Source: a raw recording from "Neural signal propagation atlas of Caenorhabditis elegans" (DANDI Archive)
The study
The authors stimulate single head neurons of immobilized, awake C. elegans one at a time with a cell-sized two-photon spot, usually about every 30 s, while imaging calcium across the head, to measure how activity passes between neurons and compare this with the wiring.

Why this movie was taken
It is a short excerpt of one of 113 wild-type-background recordings (up to 40 min each) made for the atlas; it was not chosen for what it shows. L4 larva, strain AML462: neurons carry nuclear GCaMP6s (brighter = more calcium) and the light-activated actuator GUR-3/PRDX-2. Left: fluorescence; small spots are neuronal nuclei, much larger blobs probably are not neurons. Right: dF/F against the first 7 s, orange up, blue down, saturating at ±100%, each frame averaged with the one before. A ring marks the aim from 3 s before each pulse, red during it: ASGL at 7.7–8.2 s, ADFL at 38.9–39.4 s. Two volumes/s, 0–58.99 s; each frame is a maximum projection of about 25 planes, so depth is lost. No motion or bleaching correction: movement gives paired orange and blue edges. A flash only during a pulse can be laser artefact. Scale not recorded; view may be rotated or mirrored.

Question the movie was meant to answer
Does calcium change in the targeted neuron or in other neurons around each pulse, and if so where, when and in which direction?

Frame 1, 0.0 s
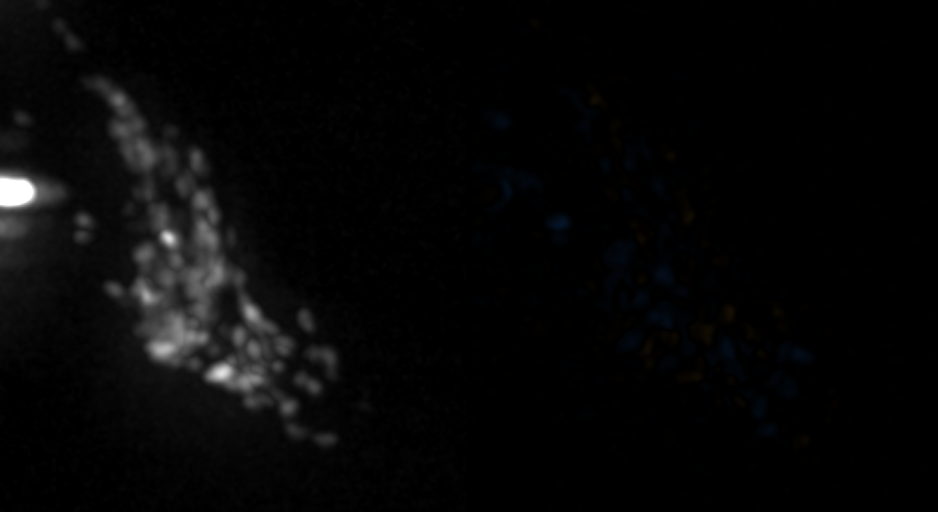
The worm's head nervous system is close to rest, with many neurons near their baseline calcium and no pulse delivered yet. The crowded small spots are neuronal nuclei of the head ganglia, whose neurites meet in the nerve ring, unlabelled here. The very bright, much larger body beside them is probably not a neuron. Known work shows that many of these neurons use graded potentials and communicate through synapses, gap junctions and diffusing neuropeptides. Depolarization admits calcium, and nuclear GCaMP6s reports it with a lag, so fast or purely voltage-based signals may be missed.

The experiment will drive ASGL, then ADFL, both amphid chemosensory neurons. Light acting through GUR-3/PRDX-2 should depolarize the target, and any later calcium change elsewhere would show where its signal may travel, directly or through intermediaries.

For now, dF/F is weak and patchy: most nuclei sit near their own 7 s mean, and the clearest deviation is a modest deficit in one of two small spots lying apart from the main ganglia. That could be spontaneous fluctuation, since the animal is awake, or slight movement. Brightness differences between nuclei do not rank activity, because reporter expression and overlap in depth also differ.

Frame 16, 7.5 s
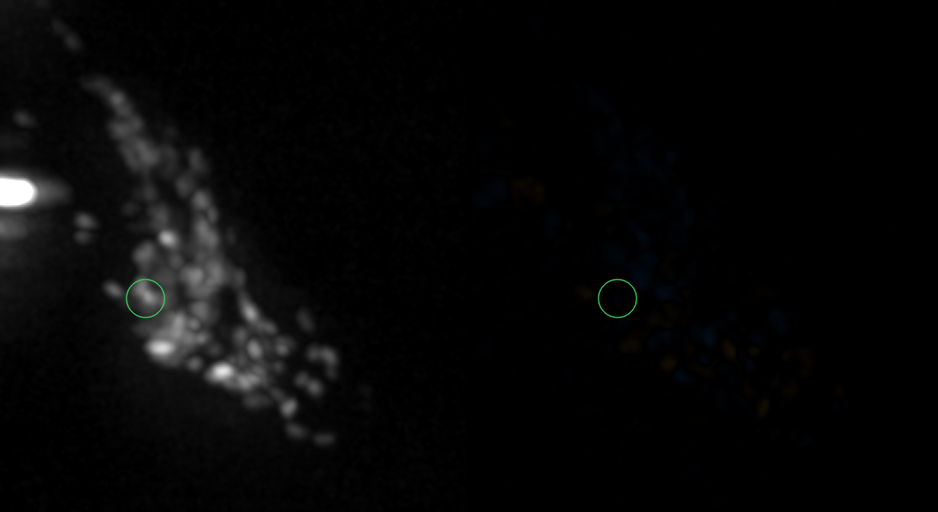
The head network reaches the first pulse still close to rest. ASGL, the aimed neuron, shows no calcium change of its own: its dF/F is essentially zero, so it offers a steady baseline just before illumination. The nucleus at the aim is the brightest inside the ring but touches at least one other in projection, so ASGL's resting level cannot be read cleanly.

No neuron shows a sustained rise or fall. The deficit noted earlier in one of the two outlying nuclei reversed within a second and faded, so it was probably a small movement rather than a calcium change. Similarly, the weak mixed gains and losses now scattered across the ganglia, and the passing edges on the large body, suggest that the awake animal's tissue shifts slightly, perhaps in depth. One bright nucleus above ASGL looks dimmer now, but its brightness has wavered before.

Next, light should engage GUR-3/PRDX-2, thought to work through hydrogen peroxide sensing, so the depolarization and nuclear calcium signal may build with a delay. A convincing response must outlast this jitter.

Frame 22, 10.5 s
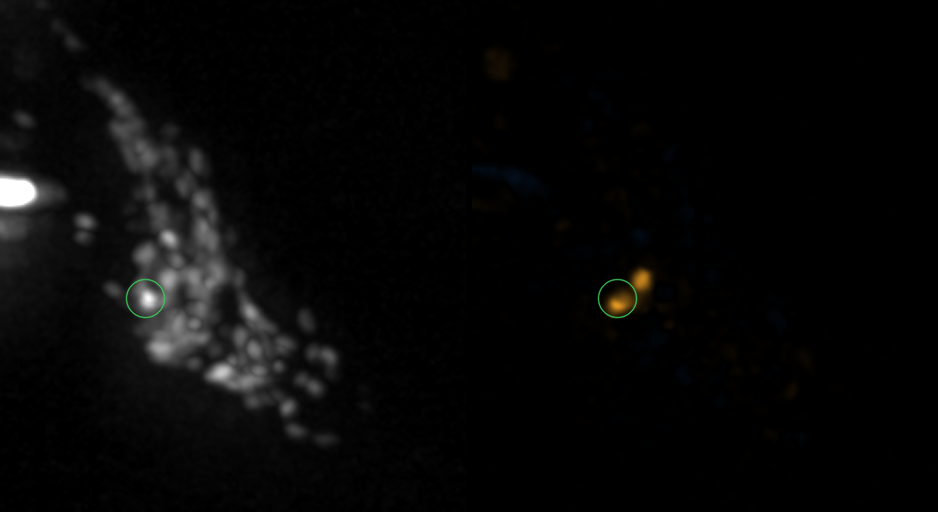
ASGL has responded to the pulse. Raw GCaMP6s fluorescence at the aim is up by nearly half in the frame during the light, which may include some laser flash, and by about 90% at 8.5 and 9.0 s with the light off, too long for artefact and much stronger than the earlier jitter. GUR-3/PRDX-2 has probably depolarized ASGL, letting calcium in through voltage-gated channels.

A second neuron, just outside the ring, then joins: its nucleus starts to brighten about 9.5 s and is strongly raised by 10.5 s, with no matching loss beside it. This delay fits signal spread from ASGL, through synapses, gap junctions or an intermediary. Stray light on a slower-responding neighbour, or spontaneous activity, remains possible after one pulse.

Within the ring, ASGL's first signal eases by 10 s, then a stronger one appears slightly lower, in step with the neighbour. The head as a whole has barely moved, so this is more likely a recruited, overlapping neuron than ASGL shifting, though a second phase of ASGL's own response is not excluded. Most other neurons stay near baseline, while the weak changes at the large body and a distant patch are probably movement.

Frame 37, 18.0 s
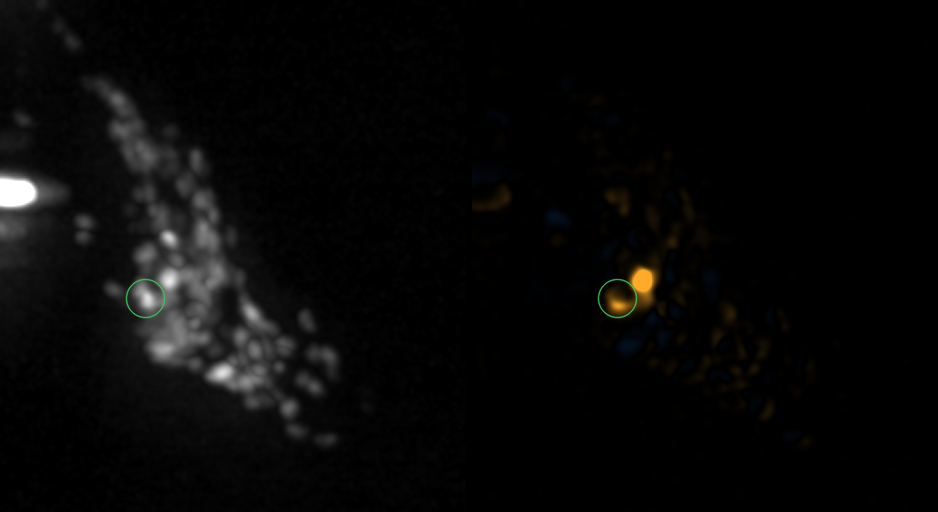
ASGL's early signal is fading while the neighbour that brightened after it stays strongly active. The nucleus at the aim peaks just after the light and again near 12 s, then falls to about half above baseline by 18.0 s. The signal in the lower part of the ring grows longer, to more than three times its local baseline at 12–13 s, then fades to a crescent. Its separate place and later peak suggest that an overlapping neuron contributes, alongside clearance of ASGL's own calcium and slow nuclear GCaMP6s.

The neighbour passes the dF/F display ceiling by 12 s, but its raw fluorescence is not saturated: it peaks near 15 s at about three and a half times baseline and has begun a slow decline by 18 s. Staying high after ASGL's decline suggests a sustained depolarization, through its own voltage-gated channels or recurrent input; regenerative depolarization has been recorded in another amphid neuron, ASEL (PMC6401061). Spontaneous activity or direct stray-light activation still fits. A weaker shoulder beside it could be a third neuron or its own blurred light.

From about 15.5 s, fine mixed gains and losses spread through the ganglia, indicating tissue movement rather than network-wide recruitment. The dimming outlying nucleus and the patch below ASGL are therefore not convincing inhibition.

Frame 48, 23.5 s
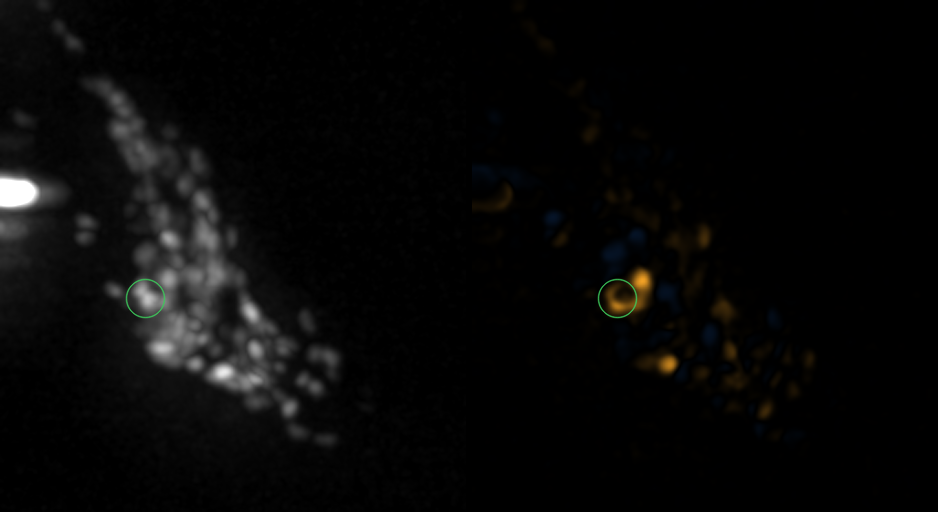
The neuron that joined after ASGL is losing calcium slowly rather than leaving a plateau. Its dF/F sits at the display ceiling until 22.5 s and drops below it by 23.5 s, but the raw fluorescence beneath that ceiling has declined steadily from its peak near 15 s and still exceeds twice baseline. Calcium entry has probably been waning for seconds while pumps and slow nuclear GCaMP6s set the pace; a weak, continuing depolarization could also stretch the fall.

The signal in ASGL's ring declines too, leaving a weak crescent to partial ring around a centre with little change. The resting brightness of the nucleus at the centre may mask the residual glow there, so the crescent fits remaining calcium in ASGL or in the overlapping neuron.

Further into the ganglia, another neuron brightens gradually from about 19 s, and its nucleus stands out by 23.5 s. Starting some 11 s after the light, this fits slow peptide or multistep signalling, but spontaneous activity is equally plausible. The dim patches above ASGL still wax and wane, so they do not establish inhibition.

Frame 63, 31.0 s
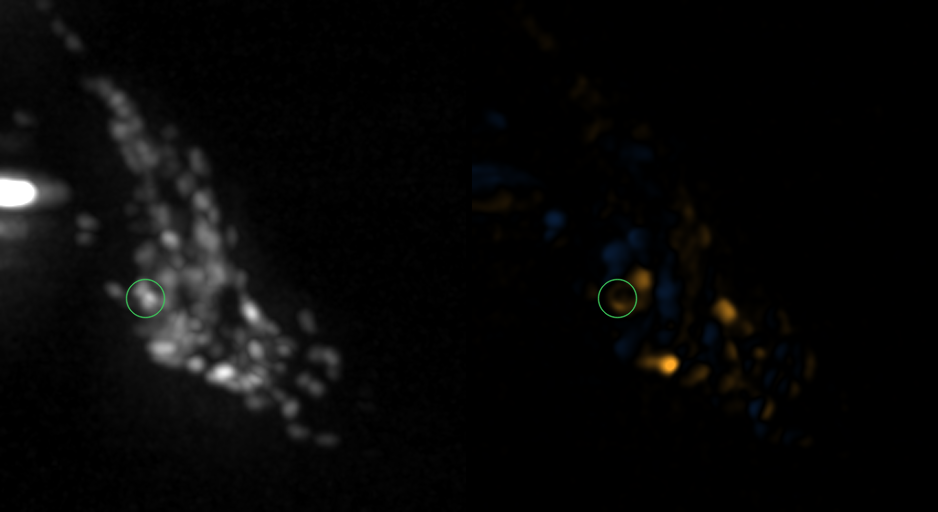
The activity that followed ASGL's pulse is winding down, while two neurons deeper in the ganglia are gaining calcium. The early-joining neighbour falls from about 170% to under 80% above baseline between 23 and 31 s. A brief brightening at 25 s fits the small depth movements that make many nuclei flicker together. Its slow fall is expected if calcium entry wanes while pumps and slow GCaMP6s set the pace. The crescent in ASGL's ring fades too, without a new rise.

Meanwhile the late-rising neuron climbs to about two and a half times baseline by 28–30 s. A second nucleus farther along, faintly raised from about 16–17 s, strengthens steadily to about 60% above baseline. Having begun roughly 8–11 s after the light and built up for a further ten seconds or more, both fit shared input, slow peptide signalling or spontaneous activity; one pulse cannot separate these.

Nuclei above ASGL and one outlying nucleus are now roughly 20–30% below baseline, after a gradual decline with no step at the pulse. Nuclei elsewhere show no shared loss, so uniform bleaching is unlikely. A slow calcium decrease is possible, but drift in depth could do the same.

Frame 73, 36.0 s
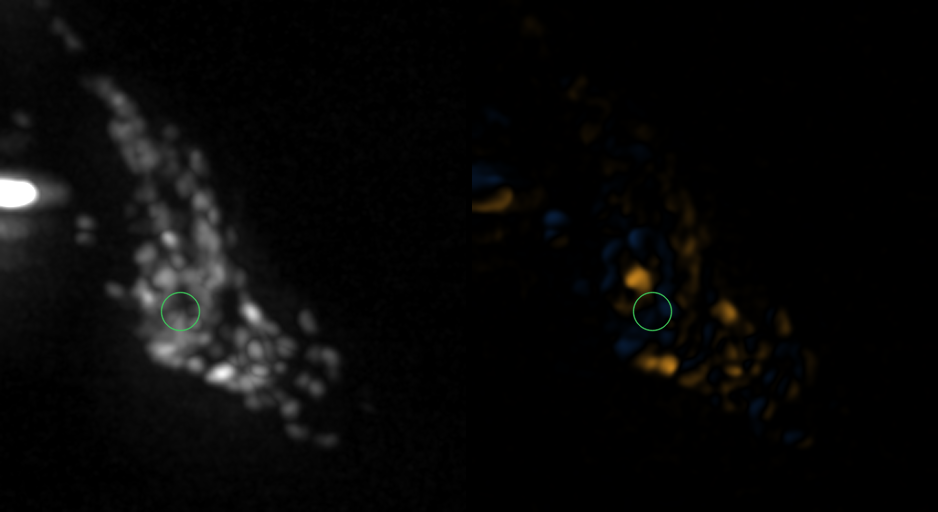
The neuron that joined after ASGL is still losing calcium, and its apparent revival is probably movement. Its signal seems to strengthen at 33–34 s, dip at 35 s and brighten at 36 s, but other nuclei, including a dim one above ASGL, flicker in the same frames. Setting this shared flicker aside, the neuron keeps declining. What remains is centred about half a nucleus to one side, where the signal has stayed nearly twice baseline since about 15 s. A second, overlapping neuron may therefore be holding its calcium there while the first recovers. A new spontaneous episode is not supported.

The residual signal in ASGL's ring keeps shrinking: the centre is close to baseline by 35–36 s and the lower part retains roughly a third, so ASGL's own response appears nearly over. Deeper in the ganglia, the late-rising neuron stays high, its dip at 36 s again fitting movement. The second late riser has stopped climbing and stays moderately raised.

The aim has moved to ADFL, which sits near or slightly below baseline before its pulse. Unfinished activity nearby and continued flicker mean that any ADFL-evoked response must be judged against a moving background.

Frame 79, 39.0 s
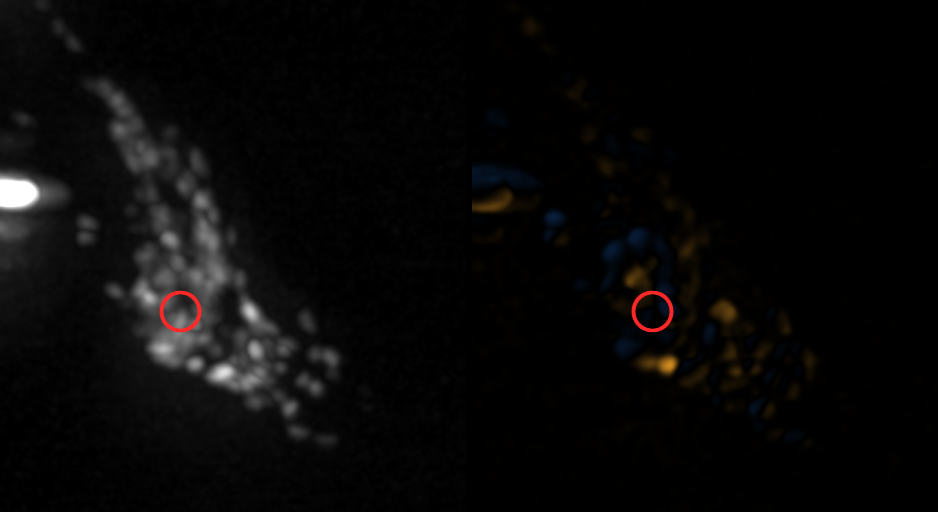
ADFL enters its pulse without a calcium rise: its nucleus stays near baseline, with a weak deficit along one side that was there before the light. At 39.0 s the light has been on for only about 0.1 s, so GUR-3/PRDX-2 signalling, calcium entry and slow nuclear GCaMP6s have had almost no time to act; this does not count as a failed response.

The neuron that joined after ASGL is approaching rest. Its signal falls to about a third above baseline by 39 s, continuing the slow decline from its peak near 15 s, while the spot overlapping it remains more strongly raised. Because this decline precedes the pulse, ADFL cannot have caused it; waning calcium entry with continued clearance is enough to explain it.

Deeper in the ganglia, the first late riser holds more than twice its baseline. Its swings, including the bright frame at 38 s, oppose those of nuclei nearer the aim, as expected if depth movement brings one group into focus and takes the other out. The second late riser is nearly steady. The dim nuclei above remain low and share the same flicker, so depth drift remains a likely explanation.

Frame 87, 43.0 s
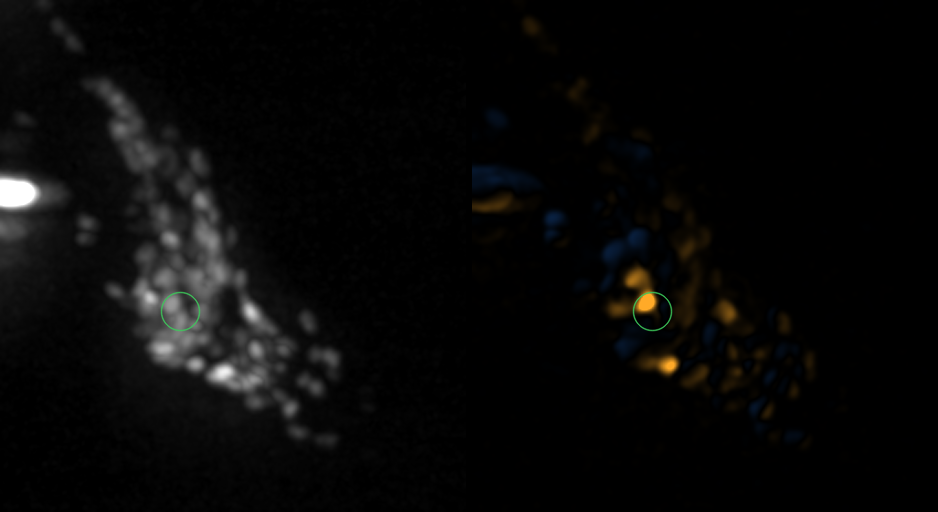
ADFL, or a neuron near it, has now probably responded to the pulse. No clear rise is evident during the light or at 40.5 s. A compact nucleus on the upper edge of the aimed area then doubles in raw fluorescence at 41.0 s, more than triples by 41.5 s, and is at the dF/F display ceiling at 42.5–43 s. A start about 1.5 s after the light went off rules out laser flash, and no comparable loss appears beside it, so calcium is probably entering. Slow build-up of GUR-3/PRDX-2 signalling could explain the delay. Because the centre of the aim changes much less, this could instead be an adjacent neuron driven by ADFL or stray light. The similar lag of ASGL's neighbour after the first pulse makes a relay plausible.

The nucleus just above, overlapping the one that joined after ASGL, begins to strengthen again. A weaker patch toward ASGL also rises by 43 s; it has its own maximum, where the later signal in ASGL's ring appeared, so it is probably that neuron reactivating modestly rather than light blurred from the edge nucleus. The deeper late risers stay raised, and the dim nuclei stay low, with no clear response to this pulse.

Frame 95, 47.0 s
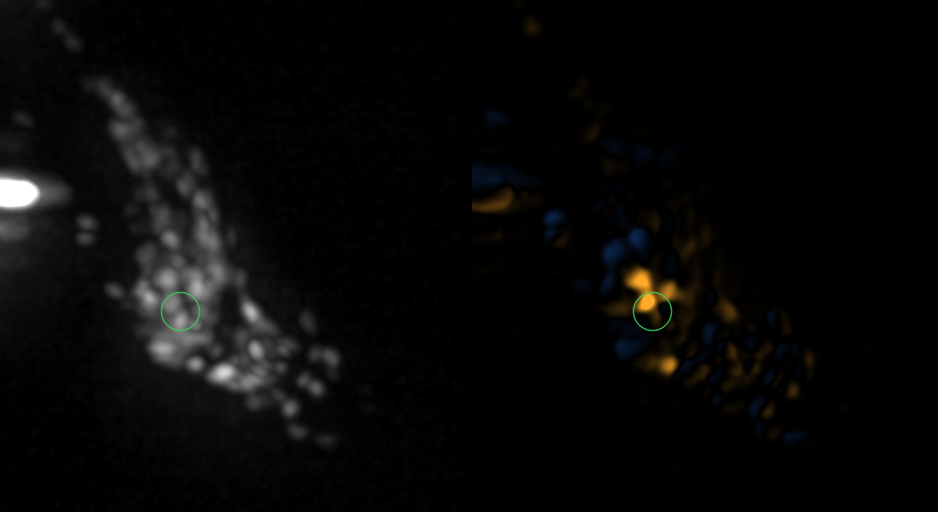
The response after the ADFL pulse is past its peak, and activity beside it is growing. The nucleus on the edge of the aim stays at the dF/F display ceiling through 47.0 s, but its raw fluorescence peaks at about four times baseline between 43 and 45.5 s and has begun to fall. Calcium entry is probably waning while clearance and slow nuclear GCaMP6s keep the signal high.

The neuron just above, probably the one that joined after ASGL, climbs to about two and a half times baseline. A further nucleus on the other side emerges from about 42–44 s and doubles by 47.0 s. Both jump at 45.5 s together with a dim nucleus nearby, so that step is depth movement over gradual rises that began some two to five seconds after the light. They may share delayed input from ADFL or an intermediary. Inside the lower part of the aim, another nucleus begins to brighten, about 20% above baseline; it is too early to call it ADFL.

The weak patch noted at 43 s fades, following the edge nucleus as if both had shared a brief drive. Deeper in the ganglia, both late risers are easing, the second to a faint level.

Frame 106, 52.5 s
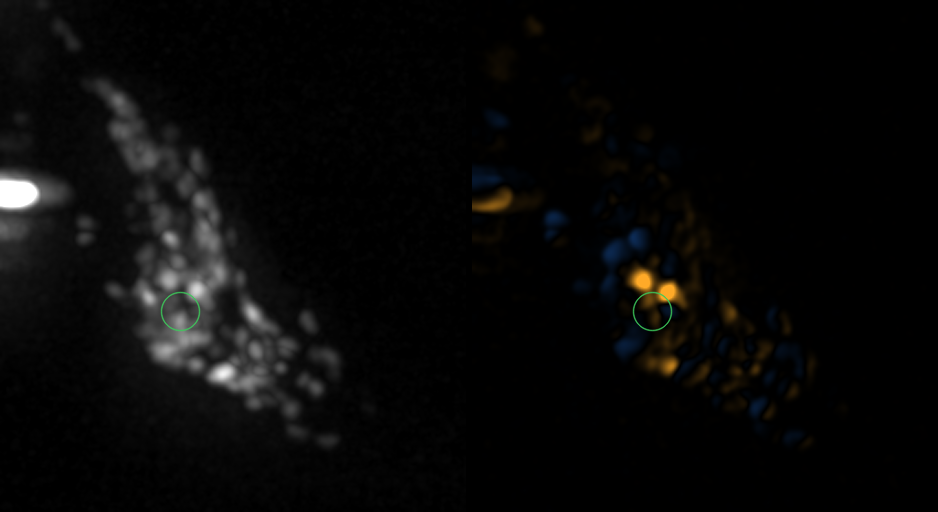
The neuron that responded after the ADFL pulse is recovering while its two neighbours stay active, so their calcium signals now separate. The nucleus on the edge of the aim leaves the dF/F display ceiling at 48–49 s and falls to about half above baseline by 52.5 s, a smooth decline from its peak at 43–45 s. Its depolarization has probably ended, letting pumps and buffering bring calcium down.

The neuron on the far side holds more than twice its baseline from about 49 s and visibly brightens in raw fluorescence. The neuron just above stays similarly high; its dip around 50–51.5 s is mostly shared flicker. Neither is blurred light from the fading nucleus. Their persistence fits self-sustained or recurrent activity, perhaps triggered through ADFL; spontaneous activity remains possible.

Inside the lower part of the aim, a further nucleus has climbed steadily to nearly 50% above baseline by 51 s. It lies as close to the centre of the aim as the nucleus that responded first, so ADFL could be either: this one answering slowly, or that one answering sooner. Delayed recruitment or unrelated activity would also fit.

The first late riser deeper in the ganglia stays strongly raised, its easing stalled.

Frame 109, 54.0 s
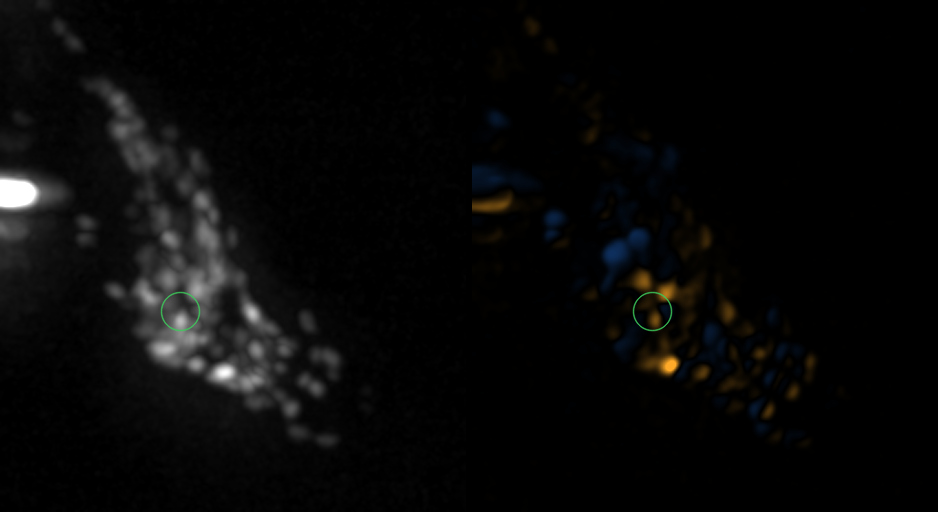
The head has probably shifted slightly in depth, so the apparent end of activity in the two neurons beside ADFL's aim is not a reliable calcium event. Both nuclei hold near the display ceiling until 53.0 s, then weaken together to a moderate level by 54.0 s. Their raw fluorescence has already dimmed by 53.5 s, whereas nuclear GCaMP6s usually takes seconds to lose its signal. In the same step, weak losses spread through the ganglia farther up, and the dimmed edge of the large body broadens. A shared closure of calcium channels or loss of common input could contribute, but would not explain these distant changes.

The same caution applies to the deeper nucleus on the opposite side of the aim, probably the first late riser, which steps up to about the ceiling: its flicker has usually opposed that of these two neurons. The nucleus inside the aim is different. Although this step flatters it, it has brightened gradually for some ten seconds to about half above baseline, so its calcium has probably risen. Whether this is ADFL responding slowly or a neighbour recruited late cannot be told from one pulse.

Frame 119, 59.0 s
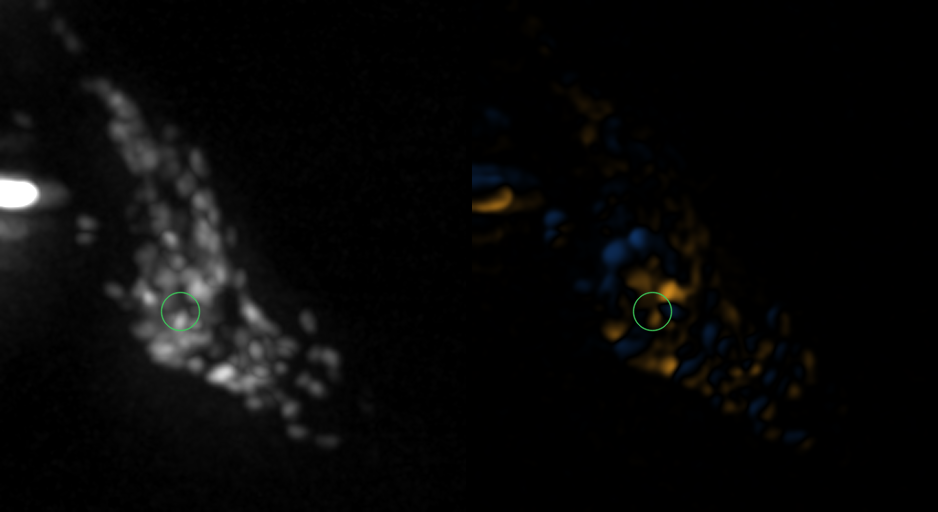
Of the two neurons beside ADFL's aim, the far one is still strongly active, while the one just above is recovering. Both strengthen at 55.0 s, weaken by 55.5 s, recover at 56.5 s and weaken again by 57.5–58 s. Swings this fast and synchronous exceed what nuclear GCaMP6s clearance normally allows, so depth movement is modulating them. Beneath the swings, the far neuron stays near twice its baseline at 59.0 s, while the other falls to about half above baseline.

On the other side of the aim, another nucleus brightens from about 54 s to roughly 80% above baseline and persists at 59.0 s. Calcium is probably rising there, but some 15 s after the light this is weak evidence for ADFL drive. The deeper neuron at the ceiling at 54 s declines. The nucleus inside the aim stays nearly half above baseline, so its rise was lasting and a slow ADFL response remains possible.

Overall, ASGL's rise is convincing. ADFL's is probable but cannot be assigned between two nuclei in its aim, and spread beyond either needs repeated pulses. The persistently dim nuclei declined gradually throughout and do not establish inhibition.

